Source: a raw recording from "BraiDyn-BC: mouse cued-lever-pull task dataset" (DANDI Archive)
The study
25 water-restricted, head-fixed mice learned over 15 sessions to pull a lever with the right forelimb within 1 s of a tone and hold it for water, while activity across the dorsal cortex was imaged. The collection links cortex-wide activity to movement and to behavioural change during learning.

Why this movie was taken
It is one excerpt of many sessions, not chosen for its content. Awake male, VGluT1-Cre::Ai162, 112 days old; GCaMP6s in excitatory neurons reports population calcium, not single cells, through intact skull. Left panel: blue-excited fluorescence, fixed contrast. Right panel: blue minus violet dF/F, against each pixel's 25th percentile in this clip, -8.7% (black) to +32.3% (white); some blood-flow signal remains on vessels. Olfactory bulbs top, visual cortex bottom, left hemisphere left. 199 frames, 0 to 59.4 s, about 0.3 s each (9 raw frames averaged), so fast events are blurred. No spatial scale. Tones (0.2 s): missed at 3.9, 8.4, 26.6, 31.2, 35.8, 40.6, 45.5, 50.1, 54.7, 59.3 s; pull too short at 13.2 s; successful at 18.2 s, water 18.8 s. Lever pulls: 14.2, 18.8, 19.6-20.3, 20.7-21.3, 21.6, 22.2-22.7 s. Licks: 4.1-4.4, 13.0, 18.5-18.6 s. Load-sensor body movement: highest 20-22 s.

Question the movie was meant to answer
Does cortical activity change around tones, pulls, licks, water or body movement, and if so where and when, and does it differ between trial outcomes?

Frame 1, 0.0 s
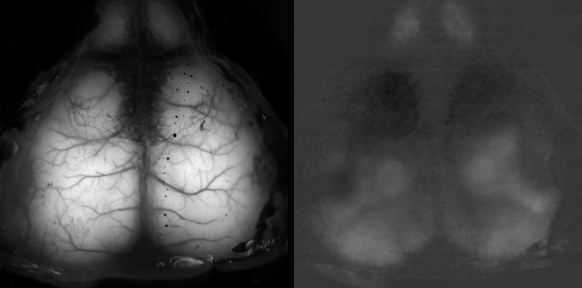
The dorsal cortex of this awake mouse is a sheet of linked areas, with frontal motor cortex behind the olfactory bulbs, then limb, trunk and whisker somatosensory cortex, and visual cortex at the back. Excitatory neurons signal by spiking and synaptic input, which let calcium in. GCaMP6s brightens as it binds that calcium, so each patch reports the pooled activity of many cell bodies and their processes, smoothed by the indicator's slow decay. Callosal axons and shared thalamic and neuromodulatory drive tend to couple the hemispheres, while a right-forelimb pull should engage left sensorimotor cortex most directly. At day 5 the mouse is probably still learning what the tone predicts, so this session can test whether cortex responds to the sound, the movement or the water.

No tone, pull or lick has yet occurred in the clip, and the cortex is in a patterned spontaneous state. Visual cortex and paired parietal-somatosensory patches are moderately above their low-activity baseline, more strongly on the right, where activity extends laterally. The olfactory bulbs are also raised, whereas frontal cortex sits below baseline, most deeply on the left. The cause is unknown: small unrecorded movements, whisking or sniffing, or a fading earlier event could contribute, and residual blood-volume signal may deepen the frontal dip.

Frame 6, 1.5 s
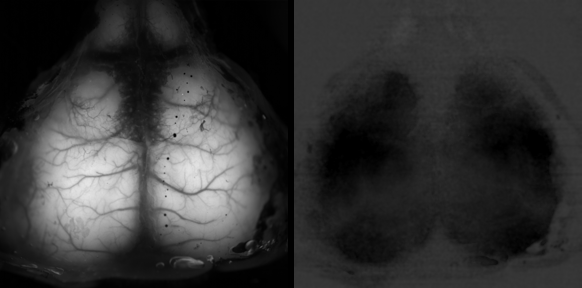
Excitatory activity is draining out of both hemispheres before any tone, pull or lick, so this is a spontaneous swing rather than a task response. The parietal-somatosensory patches fade first, earlier on the left. Visual cortex holds its calcium until about 0.6 s, then also sinks, and the olfactory bulbs fade last, after 0.9 s. The low state, first confined to frontal cortex, extends back along the lateral edge of each hemisphere and by 1.5 s is deepest in lateral somatosensory cortex, with the left side leading.

The patches fade largely in place over about a second, which fits GCaMP6s releasing calcium as firing falls, and supports the earlier idea of a fading event. Going below baseline suggests that ongoing activity has dropped too, probably through weaker shared thalamic or arousal drive, or quieter whisking. A delayed rise in blood volume, incompletely corrected, could deepen the lateral trough. Tone responses will therefore start from a moving background.

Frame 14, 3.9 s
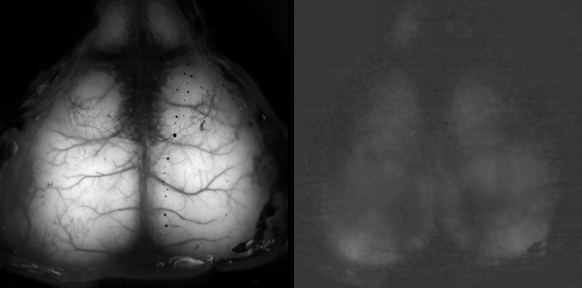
Excitatory cortex reaches its low point and then recovers before the first tone, so this is another spontaneous swing. The trough is deepest at 1.8 s across frontal and lateral somatosensory cortex in both hemispheres. At 2.1 s three linked regions lift out of it together: paired spots in medial frontal motor cortex, lateral patches probably in whisker somatosensory cortex, and midline retrosplenial cortex, while the tissue between stays low. A brief whisk or an internally generated event could explain this, but whisking was not reported here.

The event is brief: retrosplenial cortex has sunk again by 2.4 s and the lateral patches by 2.7 s. Visual and retrosplenial cortex rise at 3.0 s, dip as anterior frontal cortex and lateral foci peak at 3.3 s, then return at 3.6 s while the frontal activity narrows to medial motor cortex. Anterolateral sensorimotor cortex recovers last, more slowly on the right. This alternation argues against one uniform blood-volume change and suggests shared drive reaching areas at different times.

At 3.9 s the tone is only beginning. Visual and medial frontal activity was already raised at 3.6 s, so it cannot be counted as a sound response.

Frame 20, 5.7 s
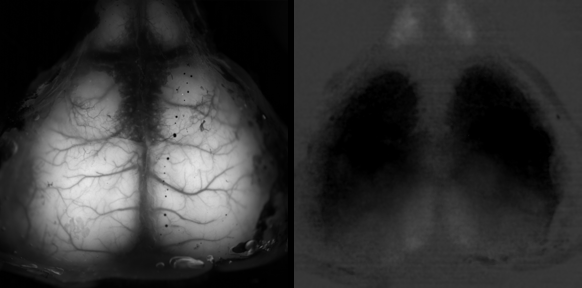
The tone and the licking that follows it at 4.1-4.4 s coincide with a brief posterior and sensory activation, followed by a deep drop in excitatory signal across both hemispheres. At 4.2 s, parietal-somatosensory, retrosplenial and visual cortex rise modestly, and both olfactory bulbs brighten to a peak near 4.5-4.8 s, probably with sniffing or arousal. The load sensor also rises, averaging 1.1 over 4-6 s against 0.3 before, so the mouse moved its body. Midline veins stand out only at 4.2 s, so lick-related brain motion or blood signal contaminates that moment.

Medial frontal motor cortex, which was raised before the tone, is already below baseline by 4.5 s. A right posterolateral patch outlasts its surroundings until about 5.1 s; it could be sensory or auditory-association cortex. The low state spreads back and laterally, leaving visual cortex until 5.4 s and midline retrosplenial cortex least affected at 5.7 s.

The trough is about as deep as the spontaneous one at 1.8 s, with the lowest areas at the bottom of the displayed range both times, so its depth is not evidence of a task response. Reduced firing is plausible, and a delayed blood-volume rise could exaggerate it. Tone, licks and body movement overlap, so none can be assigned the response.

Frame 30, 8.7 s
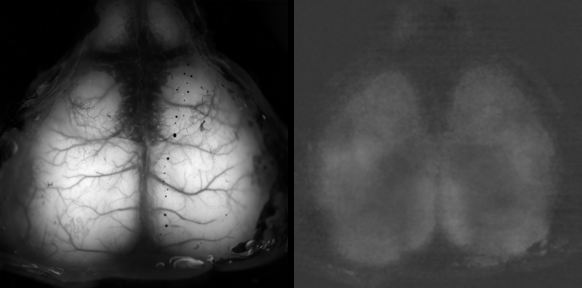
Excitatory cortex rebounds from the deep trough at both its midline and its front, and its pattern then reverses around the second tone. Retrosplenial cortex lifts first, at 6.0 s, while frontal motor cortex is still below baseline. Frontal cortex then climbs above baseline by 6.3 s and strengthens in both hemispheres by 7.2 s, as visual and retrosplenial cortex sink. The rebound's speed and this front-back opposition weaken blood volume as the main explanation for the trough, and suggest that drive shifts between frontal and posterior networks. With no lick or pull recorded, the frontal activity is probably internally generated or tied to unrecorded movement. A left lateral somatosensory patch at 7.8 s might reflect whisking.

Frontal activity peaks and visual cortex is low at 8.1 s. In the frame that begins with the 8.4 s tone, retrosplenial cortex jumps from about -4% to +5% and lateral somatosensory bands rise, while anterior frontal activity halves. Visual cortex follows by 8.7 s, making the rise broad and bilateral. Without licks, this is a cleaner candidate for tone-evoked arousal than the first trial, but a spontaneous upswing could coincide. The olfactory bulbs barely change.

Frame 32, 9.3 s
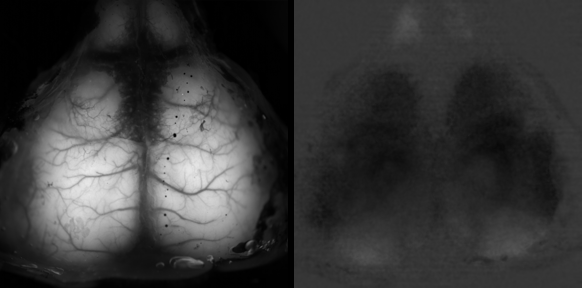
The broad excitatory rise around the second tone is short-lived, and most of cortex swings from above to below baseline within about 0.6 s. Frontal motor and central somatosensory cortex have already sunk by 9.0 s, while visual cortex stays raised in both hemispheres and small lateral somatosensory patches, probably whisker cortex, linger. By 9.3 s those patches are gone, visual cortex is fading, and a trough of moderate depth covers frontal and lateral cortex on both sides.

The olfactory bulbs, left more than right, brighten as cortex falls, so they join late rather than staying out, perhaps through sniffing. This sequence resembles the first missed trial but occurs without licks, so licking is not required. The load sensor averages 0.7 over 8-10 s against 0.3 in the preceding 2 s, so a small body movement may accompany the tone. A tone-triggered arousal or movement response followed by reduced drive is plausible, though the spontaneous swing before 1.8 s also left visual cortex and the bulbs active longest. So abrupt a fall is fast for GCaMP6s decay alone, so residual blood signal or movement may contribute.

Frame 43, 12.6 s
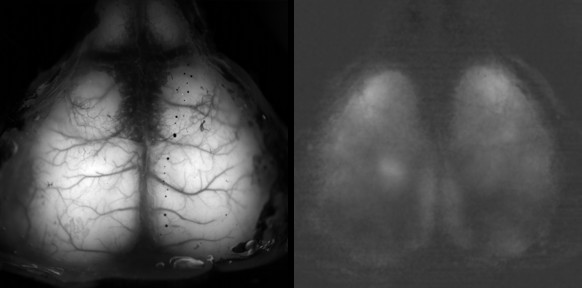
Excitatory cortex again recovers from a deep trough with no recorded tone, lick or pull, so the recovery looks internally organised or tied to unrecorded movement. The trough is deep across frontal and somatosensory cortex at 9.6-9.9 s, while visual cortex strengthens again, so the fading at 9.3 s was only a pause. At 10.2 s one pulse briefly lifts lateral somatosensory, medial frontal and retrosplenial cortex towards or above baseline before they sink again at 10.5 s, so recovery is not a smooth climb.

By 10.8 s visual cortex has dropped and anterolateral frontal motor cortex has risen above baseline in both hemispheres, with somatosensory cortex still deeply low. Retrosplenial cortex rises by 11.4 s, and frontal activity spreads back along the lateral edges by 12.0 s. Right anterolateral somatosensory cortex again recovers late, as before the first tone. This repeated opposition supports shifting network drive, although blood volume may deepen the trough.

At 12.3-12.6 s a discrete left patch lights up, probably hindlimb or trunk somatosensory cortex, reaching 11% against 6% in the matching right area. It precedes the 13.0 s lick and the next tone, and may reflect a postural shift on the right side of the body.

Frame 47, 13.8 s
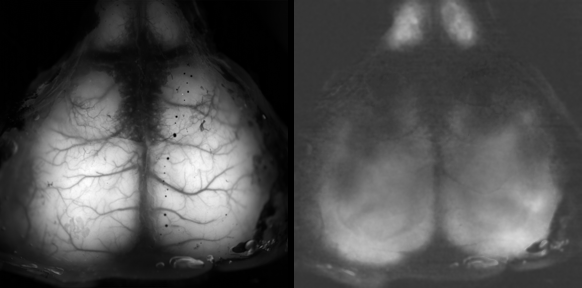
Excitatory activity moves from frontal to posterior cortex around the lick and third tone, before the recorded pull at 14.2 s. At 12.9 s, around the 13.0 s lick, nearly all cortex steps up together, with the left hindlimb-trunk patch at its strongest so far and its right counterpart close behind. The left patch then loses contrast by 13.5 s mainly because the tissue around it becomes active; its own calcium stays near 10%. The olfactory bulbs begin rising at 12.9 s and brighten strongly through 13.8 s. This start is too early to be purely tone-driven, so sniffing or arousal linked to licking is likely.

From 13.2 s, visual cortex climbs in both hemispheres, from about 5% to 20%, while anterior frontal motor cortex falls from 13% to baseline, sparing paired medial patches. A right posterolateral patch strengthens by 13.5 s, near the one that outlasted its surroundings after the first tone, which makes auditory-association cortex more plausible but not established. Left anterolateral sensorimotor cortex, in the probable forelimb area, is weaker than its right counterpart at 13.8 s, so no contralateral build-up precedes the pull. Dark vessels over the active tissue indicate some residual blood signal, but the opposing regional changes argue for redistributed drive.

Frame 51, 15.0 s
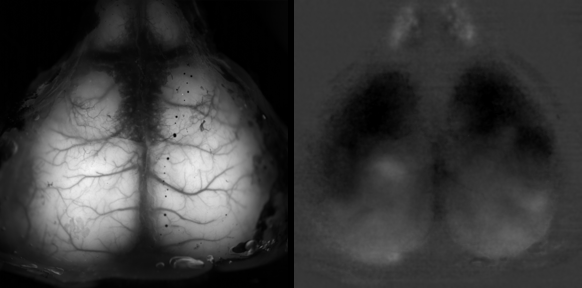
Around the short pull at 14.2 s, a sensory-posterior activation peaks on both sides and then collapses, while frontal motor cortex shows no broad activation. Posterior cortex stays high through 14.1-14.4 s. Medial somatosensory areas, probably hindlimb-trunk cortex, are raised almost equally on the two sides (about 13% left, 12% right), and the probable forelimb area is stronger on the right, the side of the pulling limb. This pattern does not look like a contralateral forelimb signal and fits bilateral postural input or arousal better.

The asymmetry appears afterwards. The right hindlimb-trunk area drops with the rest of somatosensory cortex and is slightly below baseline by 15.0 s, whereas the left shrinks to a discrete focus that stays active. Touch or posture on the right side could sustain it.

Anterior frontal motor cortex had fallen to baseline before the pull, and by 15.0 s it is deeply low with lateral somatosensory cortex in both hemispheres. Visual cortex and the olfactory bulbs fade rapidly after 14.4 s, and the right posterolateral patch again outlasts its surroundings. The trough resembles those of the missed trials, so it is not specific to a pull or outcome. Reduced shared drive is likely, but darkening over the midline sinus suggests that blood signal contributes.

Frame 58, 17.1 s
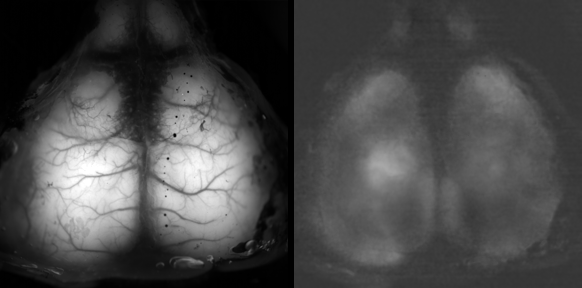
Excitatory cortex recovers from the post-pull trough with no recorded tone, pull or lick, while the left hindlimb-trunk patch stays active. Anterior frontal cortex lifts at 15.3 s, and at 15.6 s a brief pulse raises the left patch together with medial frontal and retrosplenial cortex. These fall back at 15.9 s, so the recovery is interrupted as it was at 10.2 s. Visual cortex holds until 15.6 s before sinking by 16.2 s. Anterolateral frontal motor cortex then rises above baseline in both hemispheres and peaks near 16.8 s. Lateral somatosensory cortex recovers last, on the left as well as the right this time, and retrosplenial cortex rises again by 17.1 s. A similar order after missed trials argues that this rebound is not specific to the pull.

The left patch dims to about 6% at 16.2 s, then enlarges and brightens to 16% by 17.1 s, while the right counterpart reaches half that. Growth more than 2 s after the pull cannot be slow GCaMP6s decay, so these neurons are probably driven again. The load sensor averages only 0.2 over 16-18 s, so gross movement is unlikely; sustained right-sided posture or contact remains possible.

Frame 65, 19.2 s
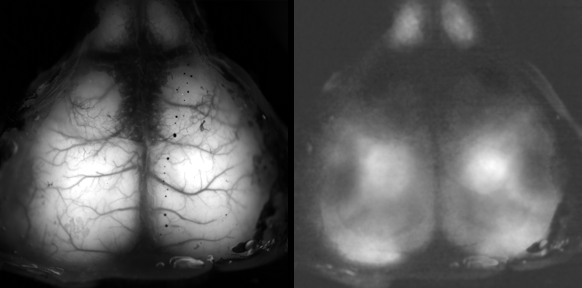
Around the successful tone, excitatory activity switches from frontal cortex to a strong bilateral sensory-posterior state. Before the 18.2 s tone, visual and retrosplenial cortex sink below baseline by 17.7 s, frontal motor cortex stays raised on both sides, and the left hindlimb-trunk patch fades by 18.0 s, ending its long activation.

The rise starts in the first frame after the tone, at 18.3 s. Retrosplenial cortex jumps from about -3% to +6%, and left lateral somatosensory cortex lights up more than the right, while anterior frontal cortex begins to fall. This mostly precedes the first lick at 18.5 s and wholly precedes the pull and water at 18.8 s, so the onset fits the tone, or arousal and small movements it evokes. By 18.6 s, during licking, hindlimb-trunk and visual cortex have climbed on both sides; a bright midline vein then marks brief motion or blood contamination. Through 18.9-19.2 s, visual cortex, the bulbs and paired hindlimb-trunk patches strengthen while anterior frontal cortex reaches baseline.

The right patch, ipsilateral to the pulling limb, reaches 30%, against about 12% around the short pull. It suggests whole-body postural adjustment rather than a purely contralateral forelimb signal; water could contribute only to the later growth.

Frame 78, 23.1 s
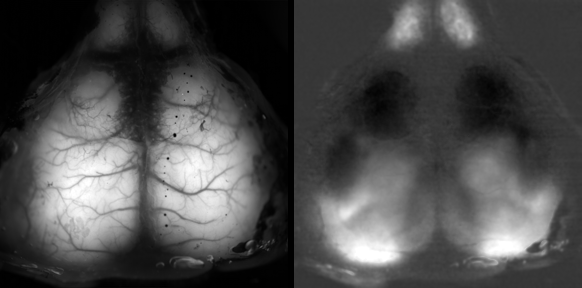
Repeated lever-pulling and whole-body movement keep posterior and body-related somatosensory cortex active for about 3 s, instead of the rapid collapse seen on earlier trials. The right hindlimb-trunk patch is near 30% from 19.2 s and stays there to 21.9 s, at the top of the displayed range, so its plateau may hide further change; the left reaches 25-29% from 19.8 s. Both fall to between half and two-thirds of this by 22.5 s although the 22.2-22.7 s pull is under way, and fade further by 23.1 s. They therefore track the 20-22 s body movement better than pulling alone, which supports postural and proprioceptive input. A left lateral somatosensory focus, perhaps forelimb or orofacial cortex, builds through 19.2-20.1 s, around one pull, and declines through the later ones.

Visual cortex and the olfactory bulbs stay high as those patches fade, probably through sustained arousal. Posterolateral activity peaks on the right near 21.9 s and on the left near 22.8 s. Anterior frontal motor cortex sinks below baseline by 19.5 s and stays low, joined by lateral somatosensory cortex at 23.1 s; reduced drive or accumulating blood volume could explain this. Reward and vigorous movement remain confounded.

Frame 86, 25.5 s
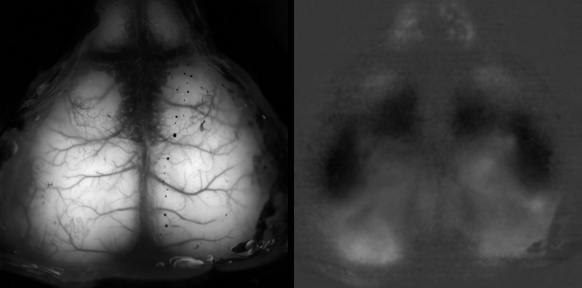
With no recorded pull, lick or tone, excitatory cortex leaves the movement-linked state and starts the front-to-back recovery seen after earlier trials. Frontal motor and lateral somatosensory cortex merge into a bilateral trough by 24.0-24.3 s. Visual cortex and the olfactory bulbs decline over about 2 s, more slowly than after the short pull, which suggests that arousal-related drive wanes gradually after sustained movement, with GCaMP6s decay adding a tail.

At 24.6 s the trough abruptly shallows on both sides, but lateral somatosensory cortex sinks again by 25.5 s, so that lift is a brief pulse of drive or residual motion or blood signal. Anterior frontal cortex keeps recovering, slightly above baseline by 25.2 s, while the motor cortex behind it stays low, so frontal cortex does not recover as one unit.

The right hindlimb-trunk patch persists faintly to 25.5 s, when the left is close to baseline; lasting postural input on the left side of the body is possible.

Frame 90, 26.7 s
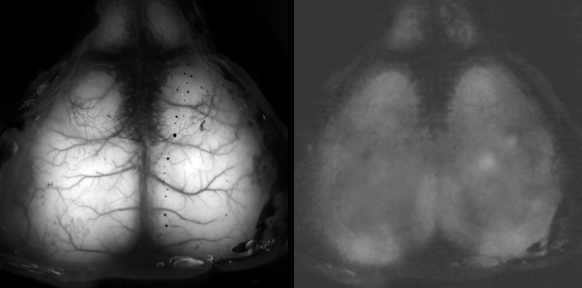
Excitatory cortex completes its frontal rebound before the 26.6 s tone, with no recorded pull or lick, and then becomes active almost everywhere as the tone arrives. Anterolateral frontal motor cortex rises from 25.8 s and peaks at 26.4 s in both hemispheres, while visual cortex on the left fades to 26.1 s. Most of the lateral somatosensory trough fills by 26.1 s, too early for the tone.

In the frame spanning 26.4-26.7 s, which includes the first 0.1 s of the tone, retrosplenial and lateral somatosensory cortex step up by about 5%. That step could be the end of the rebound, the start of a sound response, or both. By 26.7 s retrosplenial cortex has risen further, visual cortex has climbed to about 12%, and anterior frontal cortex has started to fall from its peak. Retrosplenial cortex also stepped up at the 8.4 and 18.2 s tones, so the posterior part of this change may be tone-linked while the frontal rebound is not.

The right hindlimb-trunk patch narrows to a discrete focus and brightens from 26.1 s, so it is being driven again rather than just decaying. A smaller focus lateral to it, perhaps forelimb cortex, suggests left-sided touch or a postural shift.

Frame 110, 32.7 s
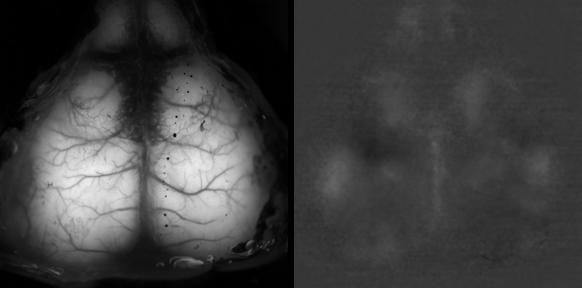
Excitatory cortex shifts from front to back after both the 26.6 and 31.2 s tones, weakly the first time, with internally driven or unrecorded-movement states between them. After the 26.6 s tone, anterior frontal activity halves from 14% to 7% by 27.3 s while visual cortex stays near 12%, and no trough follows. At 27.6 s frontal and anterolateral sensory activity returns, and the right hindlimb-trunk focus dims. From 28.2 to 28.8 s paired lateral foci, probably whisker cortex, are active together with medial frontal motor and retrosplenial cortex. Such bilateral coactivity would suit whisking or an internally generated network event; body movement is low then. By 29.7 s the lateral foci have faded close to baseline while the other two areas stay raised, and by 30.6 s most of cortex is raised, with the right hindlimb-trunk area already brightening.

Around the 31.2 s tone, anterior frontal cortex falls from 14% to 1% by 31.8 s, and paired hindlimb-trunk areas and visual cortex peak near 31.5 s, followed by the left bulb. The load sensor averages 0.6 over 30-32 s, up from 0.2, so a small movement may accompany this. By 32.7 s nearly all cortex is near baseline, except weak lateral and medial frontal foci, with no lick or pull. The cortical state beforehand may set how strong each switch is.

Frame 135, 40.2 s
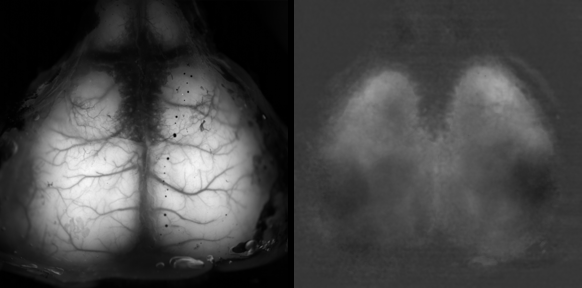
Around the missed 35.8 s tone, excitatory activity switches from frontal to sensory-posterior cortex and back, without a recorded pull or lick. Anterior frontal cortex rises on both sides from 33.0 s and reaches 14% by 35.1 s, while visual cortex forms a bilateral trough at 34.8 s, deeper on the right. A discrete left hindlimb-trunk focus is active from 33.6 s, before the tone. Posterior cortex starts to recover at 35.4 s, also before it.

After the tone, anterior frontal cortex falls from 15% to about 5% by 36.6 s, visual cortex climbs to 13% by 36.3 s, and hindlimb-trunk cortex becomes active on both sides, peaking at 36.9-37.5 s. The load sensor averages 0.7 over 36-38 s and 0.2 on either side, so this missed trial includes a small body movement. The paired patches therefore do not require pulling and fit postural input.

The right patch outgrows the left at 37.2-37.5 s and by 37.8 s contracts to a focus probably reaching forelimb cortex, suggesting touch or movement on the left. The trough is then confined mainly to anterolateral frontal cortex. From 38.7 s frontal cortex recovers as visual cortex forms a bounded bilateral trough, with brief lateral, possibly whisker, foci at 39.0-39.9 s. Raised frontal activity at 40.2 s could reflect anticipation or simply the recovery cycle.

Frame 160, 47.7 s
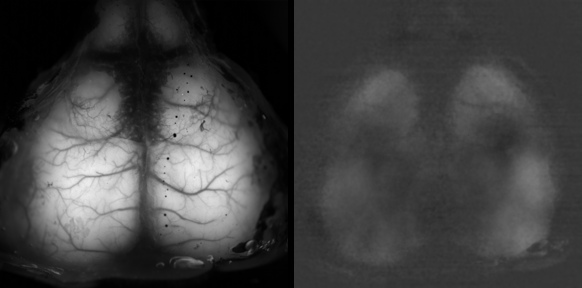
Excitatory cortex switches twice from frontal to sensory-posterior activity around missed tones, with no recorded pull or lick. Just after the 40.6 s tone, at 40.8 s, retrosplenial cortex reaches 13%, and lateral somatosensory areas, the left more extensively, peak by 41.1 s. Visual cortex rises from near baseline to 9% and anterior frontal cortex falls from 14% to 8%. A hindlimb-trunk patch then stays clear only on the left to 41.7 s, so the paired body response is not a fixed part of a missed trial.

Frontal and anterolateral sensory activity returns by 42.3 s, and from 42.9 to 44.1 s visual cortex forms a sharply bounded trough on both sides, lasting beyond 45 s on the right, while retrosplenial cortex between is less affected. This areal boundary favours reduced visual drive, although local blood-volume changes could contribute. Frontal and somatosensory cortex are raised together by 45.3 s.

After the 45.5 s tone the pattern reverses: visual cortex jumps above baseline by 45.9 s, lateral (probably whisker) cortex stays strong, and anterior frontal cortex falls from 14-16% to 3% by 46.5 s, sparing medial foci. The bulbs barely change. Recurrence strengthens a tone-linked arousal switch, perhaps with whisking. By 47.7 s it has largely faded, lasting longest in right lateral-posterolateral cortex, as anterior frontal cortex recovers.

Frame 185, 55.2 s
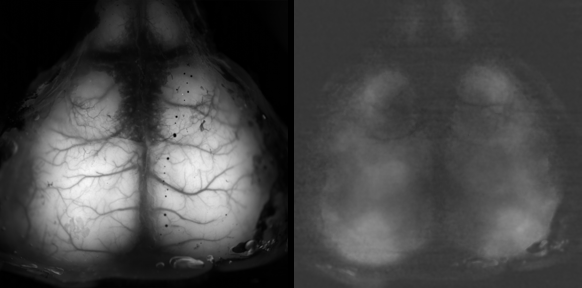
Visual and frontal cortex change separately in this interval: visual cortex rises before a tone, but anterior frontal cortex falls only after one, with no recorded pull or lick. At 48.6-48.9 s paired lateral foci, probably whisker cortex, are active with frontal motor cortex. By 50.1 s, as that tone begins, activity forms a frontal-anterolateral band while retrosplenial and medial visual cortex sink. By 50.4 s anterior frontal activity drops from 11% to under 4%, visual cortex rises modestly, more on the left, and most of cortex is near baseline by 50.7 s. This is a weak, brief version of the earlier switch.

Lateral foci return from 51.0 s and the frontal band rebuilds by 52.2 s, while visual cortex forms a sharply bounded bilateral trough at 52.5-52.8 s. Retrosplenial and visual cortex then rise at 53.1 s, and visual cortex reaches 15-20% by 54.6 s with the frontal band still strong. Posterior drive can therefore return spontaneously without silencing frontal cortex, although clearing blood volume could amplify the rise. At 54.9 s, just after the 54.7 s tone, anterior frontal activity falls from 11% to 4%, and lateral somatosensory and left hindlimb-trunk cortex brighten. By 55.2 s visual cortex is weaker and frontal cortex is already returning.

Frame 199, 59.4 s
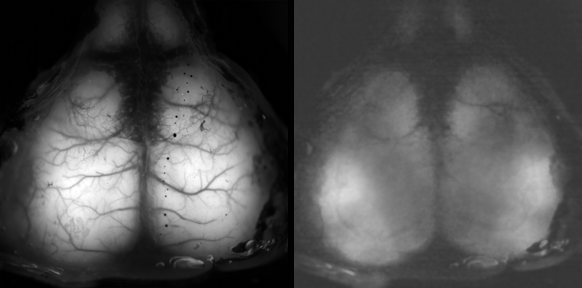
Excitatory cortex loses its posterior activity within about 0.6 s of 55.2 s, with no recorded pull or lick, then cycles back to a broad sensory rise at the final tone. At 56.7-57.0 s paired lateral foci, probably whisker cortex, are active with medial frontal motor cortex, suggesting whisking or an internal network event. Anterolateral frontal activity then extends into a lateral band by 57.9 s, while visual cortex forms a sharply bounded trough, deepest at 57.6 s, that fills by 58.8 s, last on the right. Reduced visual drive is likely, though blood volume may deepen the trough.

Lateral somatosensory cortex builds from 58.2 s and is already strong at 59.1 s, so most of that rise precedes the 59.3 s tone. Between 59.1 and 59.4 s, visual cortex climbs by 7-9% and anterior frontal activity halves while medial frontal foci persist; these changes fit the tone better.

Overall, activity also varies without recorded events, but after all 12 tones the balance moved from anterior frontal towards visual cortex, including the nine missed trials without licks. Sound or the small movements it evokes could cause this. Sustained paired hindlimb-trunk activity distinguished the single successful trial, where reward and vigorous movement remain confounded.

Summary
Excitatory neurons across the dorsal cortex share thalamic, callosal and neuromodulatory input, so their pooled calcium tends to change in linked areas on both sides. Through the minute, cortex alternated between a frontal state and a sensory-posterior state, often separated by a trough. Visual cortex and the olfactory bulbs were more active, and anterior frontal cortex less active, when the load sensor reported more body movement, even with 18-24 s left out. In the first 27 s, visual cortex and the bulbs usually faded last (9.3 s), and frontal cortex recovered before most somatosensory cortex (6.3-8.7, 10.8-12.0, 16.5-17.1, 25.2-26.7 s), with brief pulses interrupting (10.2, 15.6, 24.6 s). Hindlimb-trunk areas were raised on both sides around the short pull (14.1-14.4 s), and only the left stayed active afterwards (15.0-17.4 s). Around the successful trial and vigorous movement, paired patches rose from 18.3-18.6 s and stayed very high at 19.8-21.9 s. Later, without recorded pulls or licks, the alternation continued. Shifting drive fits the opposing regional changes, although residual blood signal probably deepened some troughs.

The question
Cortical activity changes around events, and the movie supports a tone-linked switch. From just before to just after each of the 12 tones, the balance moved from anterior frontal to visual cortex, on average about 5% down and 7% up, whatever the outcome; placing the same tone sequence at other times in the clip gave no change as large. Retrosplenial, hindlimb-trunk and lateral somatosensory cortex also rose on average, briefly. Size varied: the switch was weak after 50.1 s, and before 54.7 s visual cortex had already risen while frontal cortex fell only after the tone. Direct hearing is not the only explanation. Sounds can make mice whisk and twitch, and such movements can account for sound-evoked activity in visual cortex (PMC9905016, PMC13326863); the load sensor rose around several missed tones here (8-10, 30-32, 36-38 s). Licks overlapped with tones or pulls, and no water-specific response can be separated. No contralateral forelimb signal stood out around the short pull. The successful trial had much stronger and longer bilateral hindlimb-trunk activity, but with one success and one short pull, outcome cannot be separated from movement.

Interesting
1. The left hindlimb-trunk area brightened until 17.1 s, over 2 s after the short pull, at twice the level of the right, although the two had been nearly equal during the pull and body movement was low at 16-18 s. Sustained right-sided posture or contact could drive it. I am confident of the asymmetry but not its cause. Paw video, limb stimulation to map the area, and local anaesthesia would test this.

2. Lateral foci recurred with medial frontal cortex without a recorded pull or lick (2.1, 28.2-28.8, 48.6-48.9, 56.7-57.0 s), mostly while the load sensor was low. This could be whisking-related sensorimotor coupling or an internally generated event. Confidence is moderate that the pattern recurs, low about whisking. Whisker video, a whisker-stimulation map and whisker trimming could separate these.

3. Visual cortex formed bounded bilateral troughs while frontal cortex was raised (34.8, 39.0, 43.8, 52.5, 57.6 s), and rose again before or around the next tone. Visual thalamic or arousal drive may switch by area. Confidence is moderate for areal control, low for the mechanism. Pupil recording, darkness, thalamic recording and separate haemodynamic imaging would help.

